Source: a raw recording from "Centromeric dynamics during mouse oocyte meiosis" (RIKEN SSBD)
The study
Confocal time-lapses of SUMO, PIAS ligases, Sgo2 and PP2A at centromeres, and of centromeric cohesion, in mouse oocytes.

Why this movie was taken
The set films tagged SUMO2 and SUMO3 in conjugatable (gg) form, and SUMO3 also in non-conjugatable (ga) form, presumably as a control. This oocyte expresses SUMO2 gg, going by the folder name. Green is tagged SUMO; magenta is not named and is probably H2B-mCherry (chromosomes). No treatment is stated. It is one of two recordings in its session, probably consecutive parts. Single panel: a maximum projection of 10 planes 2.7 µm apart, so depth is lost and objects at different depths can overlap. 0.085 µm per pixel; the 30 µm field is smaller than a whole oocyte. 15 frames about 9.41 min apart, 0 to 131.7 min from the start of recording; the starting stage is not recorded. One frame is missing and black. Whole-field jumps are probably re-centring. Smoothed, gamma 0.8, one fixed contrast per channel, so a weak channel can show mostly background; bleaching is uncorrected.

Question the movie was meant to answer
Where is tagged SUMO2 relative to the chromosomes, and does its distribution or brightness change over the recording?

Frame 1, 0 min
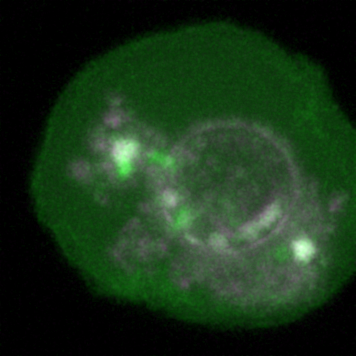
This mouse oocyte is most likely still in prophase I arrest, with its germinal vesicle intact. In the 30 µm field, the SUMO2-filled body is about 27 µm across, the size of a germinal vesicle, and ends sharply against darker surroundings, which I read as cytoplasm. The round structure inside, about 11 µm wide, is then the nucleolus. Chromatin, assuming the second marker is H2B, rims it and clumps nearby, resembling the surrounded-nucleolus arrangement of fully grown oocytes.

SUMO2 is a small protein that E1, the E2 UBC9 and ligases such as PIAS attach to lysines through its exposed C-terminal diglycine; SENP proteases remove it. The tagged SUMO2 gg can join this cycle, but its signal cannot distinguish free from conjugated protein. Here it pervades the nucleoplasm and concentrates with the brightest chromatin clumps, probably chromocentres of clustered pericentromeric heterochromatin. Other SUMO2 foci beside the nucleolus contain little H2B, so they may be nuclear bodies. Overlap in the projection does not prove contact.

On resumption of meiosis, the envelope breaks down, the nucleolus disperses and chromatin condenses into bivalents, whose centromeric cohesion is protected by Sgo2–PP2A. The experiment asks whether SUMO2 stays with chromatin, particularly near centromeres, or redistributes.

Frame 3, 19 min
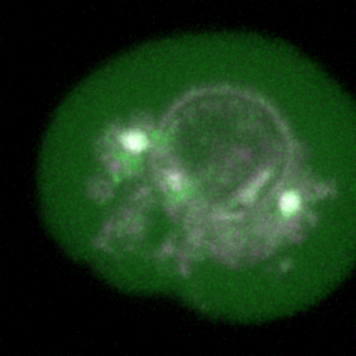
The oocyte keeps its germinal vesicle (GV) closed while the envelope flexes and the contents shift inside it. SUMO2 still ends abruptly at the nuclear border and the H2B-rimmed nucleolus is intact, so neither envelope breakdown nor bivalent condensation has begun. The GV outline goes from angular to smoother, with an inward fold from 9 min, and by 19 min 4 µm or so of chromatin-free nucleoplasm separates the lower chromatin mass from the envelope it nearly touched at 9 min. In other mouse oocytes, cytoplasmic actin and microtubule forces agitate the GV and its contents; that is probable here, although rotation would also change this projection.

SUMO2 stays with the two brightest H2B clumps, supporting stable enrichment at probable chromocentres. The H2B-poor foci look more diffuse by 19 min, perhaps because these bodies are dispersing or merging, or have moved between the widely spaced planes. The right clump's dimming at 9 min and recovery suggests such sampling matters, so I infer no change in SUMOylation.

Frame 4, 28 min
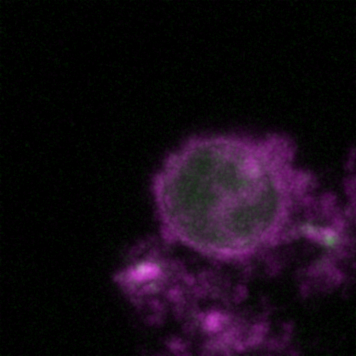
The oocyte has most likely resumed meiosis and undergone germinal vesicle breakdown since 19 min. Nucleoplasmic SUMO2 has dropped almost to background and its sharp nuclear border is gone, while the chromatin remains clearly labelled, as expected if the envelope became permeable and soluble SUMO2 escaped. A GV 27 µm wide emptying into an oocyte typically about 80 µm across would dilute it roughly 25-fold. Focus drift alone would not spare the chromatin, gradual bleaching would not be this abrupt, and remaining SUMO2 argues against total channel failure.

The nucleolus is still round, about 11 µm wide and rimmed by H2B, so its disassembly lags behind envelope failure; weak SUMO2 persists throughout it. The chromatin is clumpier, consistent with early condensation, but no bivalents are resolved.

SUMO2 remains brightest on a few H2B clumps, probably chromocentres, though far more weakly than before, and a thinner layer stays on the rest of the chromatin, well above the emptied nucleoplasm. A chromatin-bound share has therefore outlasted the soluble pool. SENP deconjugation, or loss of the free SUMO2 that sustains conjugation, could explain the dimming of the clumps. The earlier inward fold may have foreshadowed breakdown.

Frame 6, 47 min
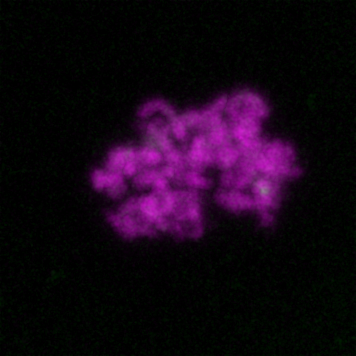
The nucleolus disassembles, and its chromatin joins a single condensing mass, confirming that the oocyte has resumed meiosis. The body, about 11 µm wide at 28 min, is a SUMO2-rich, H2B-poor remnant of roughly 3 µm at 38 min and no longer a distinct round body by 47 min. In other oocytes, CDK1–cyclin B activity drives envelope breakdown, nucleolar disassembly and condensation together, so it probably does here.

The chromatin draws in from about 20 to 18 µm across between 38 and 47 min and becomes thick, H2B-bright lobes and loops, probably forming bivalents that overlap too much to count. Condensation, along with microtubules growing around the chromosomes, could pull them together, though neither spindle nor actin is labelled.

SUMO2 loses most of its brighter chromatin patches, but a thin, fairly even coat stays over the whole chromatin mass and does not weaken between 38 and 47 min. One distinct focus about 1 µm wide lies at the edge of the mass and may descend from the chromocentre-associated spot seen earlier; a fainter patch about 2 µm wide in an H2B-poor gap could be what is left of the nucleolus. So SUMO2 still marks the chromosomes as a group, without a spot on each as a centromere signal should give. Deconjugation, dilution or bleaching could explain the loss of the patches.

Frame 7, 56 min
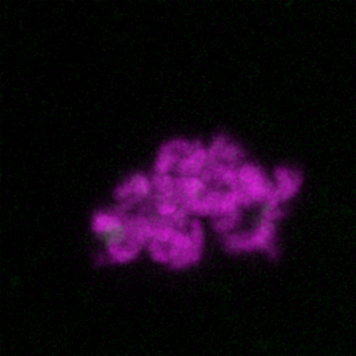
The oocyte continues early prometaphase-like condensation, and its chromosomes begin to separate from one another. H2B now outlines rounder lobes and loops 3–4 µm across, with clearer gaps between them, and one lobe has opened into a ring. That size suits mouse bivalents, whose homologues are held by chiasmata and arm cohesion, but overlap still prevents counting. The mass stays about 18 µm wide and its lower cleft persists, so the rapid gathering seen earlier has slowed and no metaphase plate has formed. Its small shift as a whole could be cytoplasmic movement or re-centring.

SUMO2 keeps its thin coat over the condensing chromosomes at about the same level as at 47 min, so a share of it is retained on chromatin after the soluble pool has gone. Its compact focus at the edge of the mass is no longer distinct, and a dimmer, roughly 2 µm patch lies at the opposite end, partly in an H2B-poor gap beside a bright lobe. This weakens the idea of a lasting chromocentre mark. Rapid conjugation–deconjugation is possible, as are remnants of nuclear structures moving between planes. SUMO2 shows no spot on each chromosome, so centromeric enrichment cannot be told from the general coat.

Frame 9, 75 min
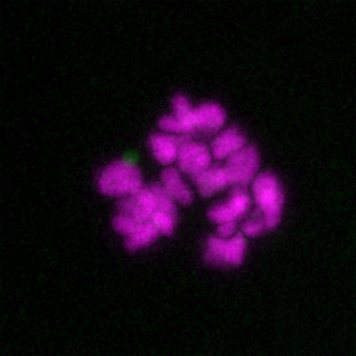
The oocyte's chromosomes have compacted into separate bodies, most likely bivalents, during early prometaphase I. The H2B-marked loops and the ring seen at 56 min are replaced by brighter, solid blocks, many 2–4 µm long with dark gaps between them, probably through condensin-driven shortening; better focus may sharpen them too. About a dozen are distinguishable, but overlap in the lower-left cluster hides the rest of the expected 20.

The group also rearranges, from a flat mass about 18 by 11 µm to a rounder arc about 16 by 15 µm around a wider chromosome-free cleft. In other mouse oocytes, bivalents individualize and spread over a growing ball of microtubules at this stage, which probably explains this, although rotation could contribute. There is no metaphase plate.

SUMO2 still coats the bivalents, but at roughly half its 56 min level while H2B brightens, so the mark is being removed, exchanged away or bleached. The coat is uneven, with slightly brighter patches 1–2 µm across on several bodies; without a centromere marker these cannot be called centromeric. The brightest signal is one round spot, about 1.2 µm wide, mostly outside H2B beside an outer chromosome. This favours a remnant of a nuclear structure or other SUMO2-rich particle over a chromocentre mark, though its continuity with the 56 min patch is uncertain.

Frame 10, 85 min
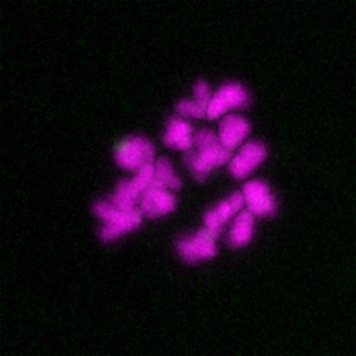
The oocyte continues to individualize its chromosomes in early prometaphase I, now about an hour after envelope breakdown. The crowded cluster on one side of the cleft has loosened into an elongated chain, and the opposite arm resolves into smooth ovals 2–3.5 µm long, so about 15 H2B-marked bodies, probably bivalents, are distinguishable, up from a dozen. The group remains about 16 µm across, so its members are mainly separating and turning within the same space. In other mouse oocytes, a growing microtubule ball and chromosome-bound motors push bivalents apart, leaving them around its surface. The lengthening chromosome-free cleft fits this, but tilting in projection could also open it. There is still no metaphase plate.

SUMO2's round spot persists, about 1.1 µm wide and only slightly dimmer than at 75 min, and now overlaps the rim of what is probably the same outer chromosome, on a different side of it; the bright H2B there makes it look fainter than it is. Continued proximity hints at attachment, but overlap cannot prove it. SUMO2's coat on the bivalents weakens by about a quarter, with a few brighter patches that cannot be assigned to centromeres.

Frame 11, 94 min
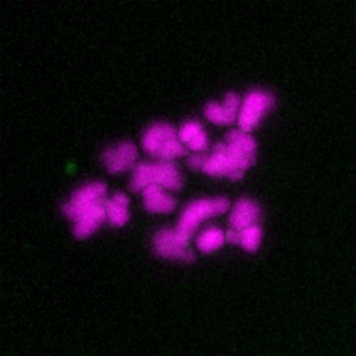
The oocyte's bivalents keep spreading and turning in early prometaphase I, still with no metaphase plate. The H2B-marked group widens from about 16 to 18 µm as the chain on one side of the cleft breaks up: a cross-shaped body and a smaller neighbour now stand clear of the rest. A straight rod on the opposite side has become a bent arm, possibly by overlap, and a nearby oval now appears round, probably because it tilted. About 15 bodies remain distinguishable, as new overlaps offset the separation. Pushing and turning by microtubules and chromosome-bound motors would explain this, but whole-group rotation could contribute.

SUMO2's focus, about 1 µm wide and as bright as at 85 min, is now separated from the nearest H2B-marked chromosomes by nearly 2 µm. If this is the same particle, it has detached or was only overlapping before. The gap strengthens the case for a non-chromosomal body, perhaps a remnant of a nuclear structure. On the bivalents themselves, SUMO2's coat continues to thin but is still detectable; it shows no regular centromere-like pattern.

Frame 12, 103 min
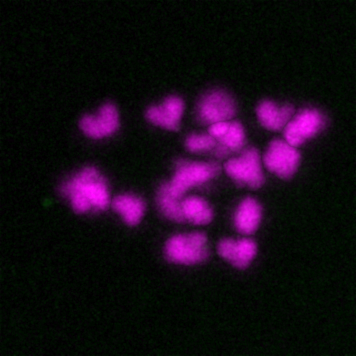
The oocyte's bivalents spread apart more strongly, but they have not formed a metaphase plate. The H2B-marked group lengthens from about 18 to 23 µm, while its other dimension stays near 15–16 µm. A bivalent that nearly touched its neighbours now lies about 2 µm from them, and a crowded clump has resolved into separate bodies. About 16–17 are distinguishable, though overlaps still prevent a full count. Microtubule growth and sorting by motors probably drive this, as in other oocytes. Tilting could lengthen the projection, but would less easily explain the independent changes in neighbour spacing.

Several bodies are heart- or V-shaped, as expected if homologues joined by chiasmata are bent or seen obliquely; anaphase separation is not evident.

SUMO2 remains as a focus outside the chromosomes, about half as bright as at 94 min and smaller. If it is the same particle, it has moved around the outermost H2B-marked body, further weakening the case for fixed chromosomal attachment. Its dimming may reflect focus, dissolution or bleaching. A faint SUMO2 coat remains on the bivalents, with small brighter spots on a few of them; they are too few and too irregular to be called a centromere signal.

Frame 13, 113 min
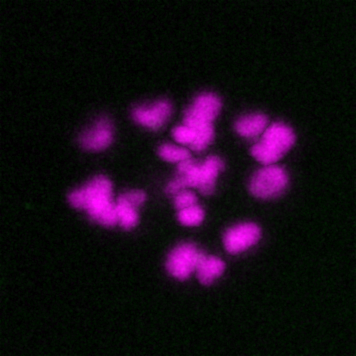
The oocyte's bivalents rearrange into a rounder, shell-like group, still without a metaphase plate. The H2B-marked group shortens from about 23 to 19 µm while its other dimension stays near 16 µm, so much of the earlier lengthening was temporary or due to tilt. Neighbours do not move uniformly: the three bivalents on one flank shift inward, yet a gap of about 2 µm opens beside them as a previously adjacent body joins the central cluster. A nearby oval also turns and separates, while two bodies at the group's edge come together. About 15–17 remain distinguishable.

Most bodies now surround a central column. In other oocytes, bivalents move over the microtubule ball's surface and form a prometaphase belt before congressing. This could be that shell or early belt in projection, but depth is lost.

SUMO2's focus has dimmed by about half again and, if the same particle, now lies about 3 µm from the nearest bivalent, up from 1.5 µm. It therefore does not follow the chromosome. SUMO2's faint coat persists on the bivalents, with spots about 1 µm wide on three or so of them. These could be centromeric or not; most bivalents show none.

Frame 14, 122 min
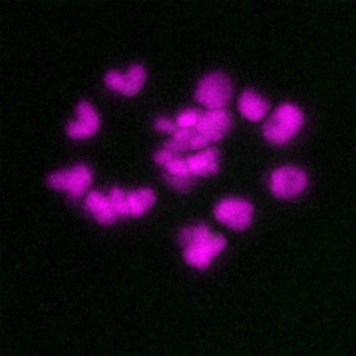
The oocyte's bivalents spread outward again around a tighter central cluster, still in prometaphase I with no metaphase plate. The H2B-marked group widens from about 19 to 22 µm. Of two V-shaped bivalents on one flank, one moves about 2 µm and the other about 1 µm outward relative to the group, a clump below them splits into a separate body and a short chain, and a gap of 1.5–2 µm opens between two neighbours on the opposite flank. Meanwhile the central column broadens and draws in, and two lower bodies come to overlap. Rotation may contribute, but these unlike motions suggest that bivalents are pushed and pulled individually, probably by microtubule motors and early, unstable kinetochore attachments.

About 16–18 bodies are distinguishable. Most form a loose ring, while the crowded centre probably includes bivalents on the near or far side of a microtubule ball. The joined V shapes indicate that homologues remain linked.

SUMO2's extrachromosomal focus is no longer detectable, through dissolution, bleaching or movement out of view. Its coat on the bivalents is now barely above the surrounding cytoplasm, apart from one small spot on a lower body. No repeated centromeric pattern appears.

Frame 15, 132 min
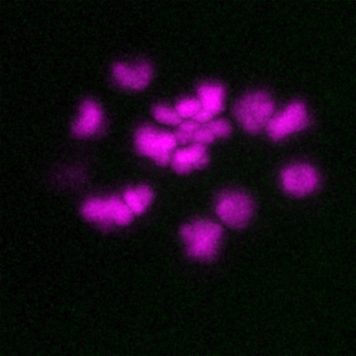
The oocyte stays in prometaphase I: its bivalents keep turning and shifting in depth, but form no metaphase plate. Most of the loose outer ring holds its place, so the outward spreading has slowed. The crowded centre loosens, with one H2B-marked body about 3 µm wide now distinct on its flank and smaller ovals resolved beside it, while the chain below becomes more compact. Motors and changing kinetochore–microtubule attachments probably drive this, but tilting could also reveal hidden bodies.

One outer bivalent fades to a faint H2B haze while its neighbours remain bright. It has most likely left the imaged depth; selective bleaching or chromatin loss is unlikely. About 16–18 bodies remain distinguishable, and part of the shortfall from 20 may lie outside the stack. Homologue separation is not evident.

SUMO2 on the bivalents is now only a trace above its surroundings, small enough that spill-over from H2B could account for it. This ends a slow decline rather than a single drop: the nucleoplasmic pool vanished at envelope breakdown, but a thin chromosomal coat outlasted it by about an hour and a half. Diffuse SUMO2 signal in the cytoplasm has meanwhile crept up since 38 min, possibly through release from chromosomes or new synthesis. Low-level centromeric SUMOylation is not excluded.

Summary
SUMO2 is attached to proteins by E1, UBC9 and ligases and removed by SENPs; this marker shows free and conjugated protein together. From 0 to 19 min the oocyte, probably in prophase I, kept its germinal vesicle closed: SUMO2 filled the nucleoplasm and was enriched at H2B-bright probable chromocentres and H2B-poor foci. By 28 min nucleoplasmic SUMO2 had almost vanished, most likely because the envelope broke down and soluble protein escaped, but a thin coat stayed on the chromatin. The nucleolus outlasted this, shrinking to a remnant at 38 min and losing its form by 47 min as chromatin condensed into one mass. CDK1–cyclin B probably drove these steps. Between 56 and 75 min solid, separate chromosomes emerged, probably bivalents. From 85 to 132 min they turned and spread unevenly, leaving a loose ring around a crowded centre, while their SUMO2 coat faded to a trace. Microtubules and motors probably moved them, though neither was labelled. Recording ended in prometaphase I, without a metaphase plate or evident homologue separation.

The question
The movie answers this in large part. SUMO2 pervades the germinal vesicle at 0–19 min and overlaps the brightest H2B clumps; by 28 min the nucleoplasmic pool is nearly gone. SUMO2 then coats all the chromosomes, steadily from 38 to 56 min, at half that level by 75 min, and close to background by 122–132 min. A separate focus lies mostly beside or outside chromosomes (75–113 min). Small spots appear on a few bivalents (103–122 min), but no repeated centromere pattern does. The non-conjugatable SUMO3 oocytes also fill the nucleus and empty at breakdown, yet their chromatin signal falls to about 1% of H2B within some 45 min, against about 5% here, so the lingering coat probably includes conjugates. Two controls with a different paralogue, display scaling set per movie, no centromere marker, projection and uncorrected bleaching limit this; low centromeric SUMOylation is not excluded.

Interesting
1. A chromatin-bound SUMO2 coat outlives the soluble pool by about an hour and a half. Slow SENP removal or falling conjugation could explain its decay. The coat is clear, the cause uncertain. Compare SUMO2 gg with SUMO2 ga, inhibit E1 or deplete SENPs, and measure recovery after photobleaching. The companion recording, which begins with the same bivalent layout, regains small SUMO2 spots near metaphase I and strong chromosomal SUMO2 after homologues separate, so the decline is probably not permanent bleaching.

2. A SUMO2 focus, if one particle, moves relative to chromosomes and shrinks (75–113 min). A similar body persists in another SUMO2 oocyte. It may be a nuclear remnant that survives breakdown; confidence is moderate that it is non-chromosomal, low on identity. PML bodies are reported absent from mouse oocytes, where SUMO occupies the nucleolus and pericentromeric heterochromatin (PMC9194678), so co-image nucleolar and centromere markers, with finer z and time sampling.

3. SUMO2 and the rounded nucleolus persist at 28 min, after nucleoplasmic loss. Nucleolar disassembly may have a later threshold than envelope permeabilization, and may release its SUMO2 slowly. The order is fairly secure, the mechanism speculative. Image a nucleolar protein and an inert nuclear tracer during graded CDK1 inhibition.

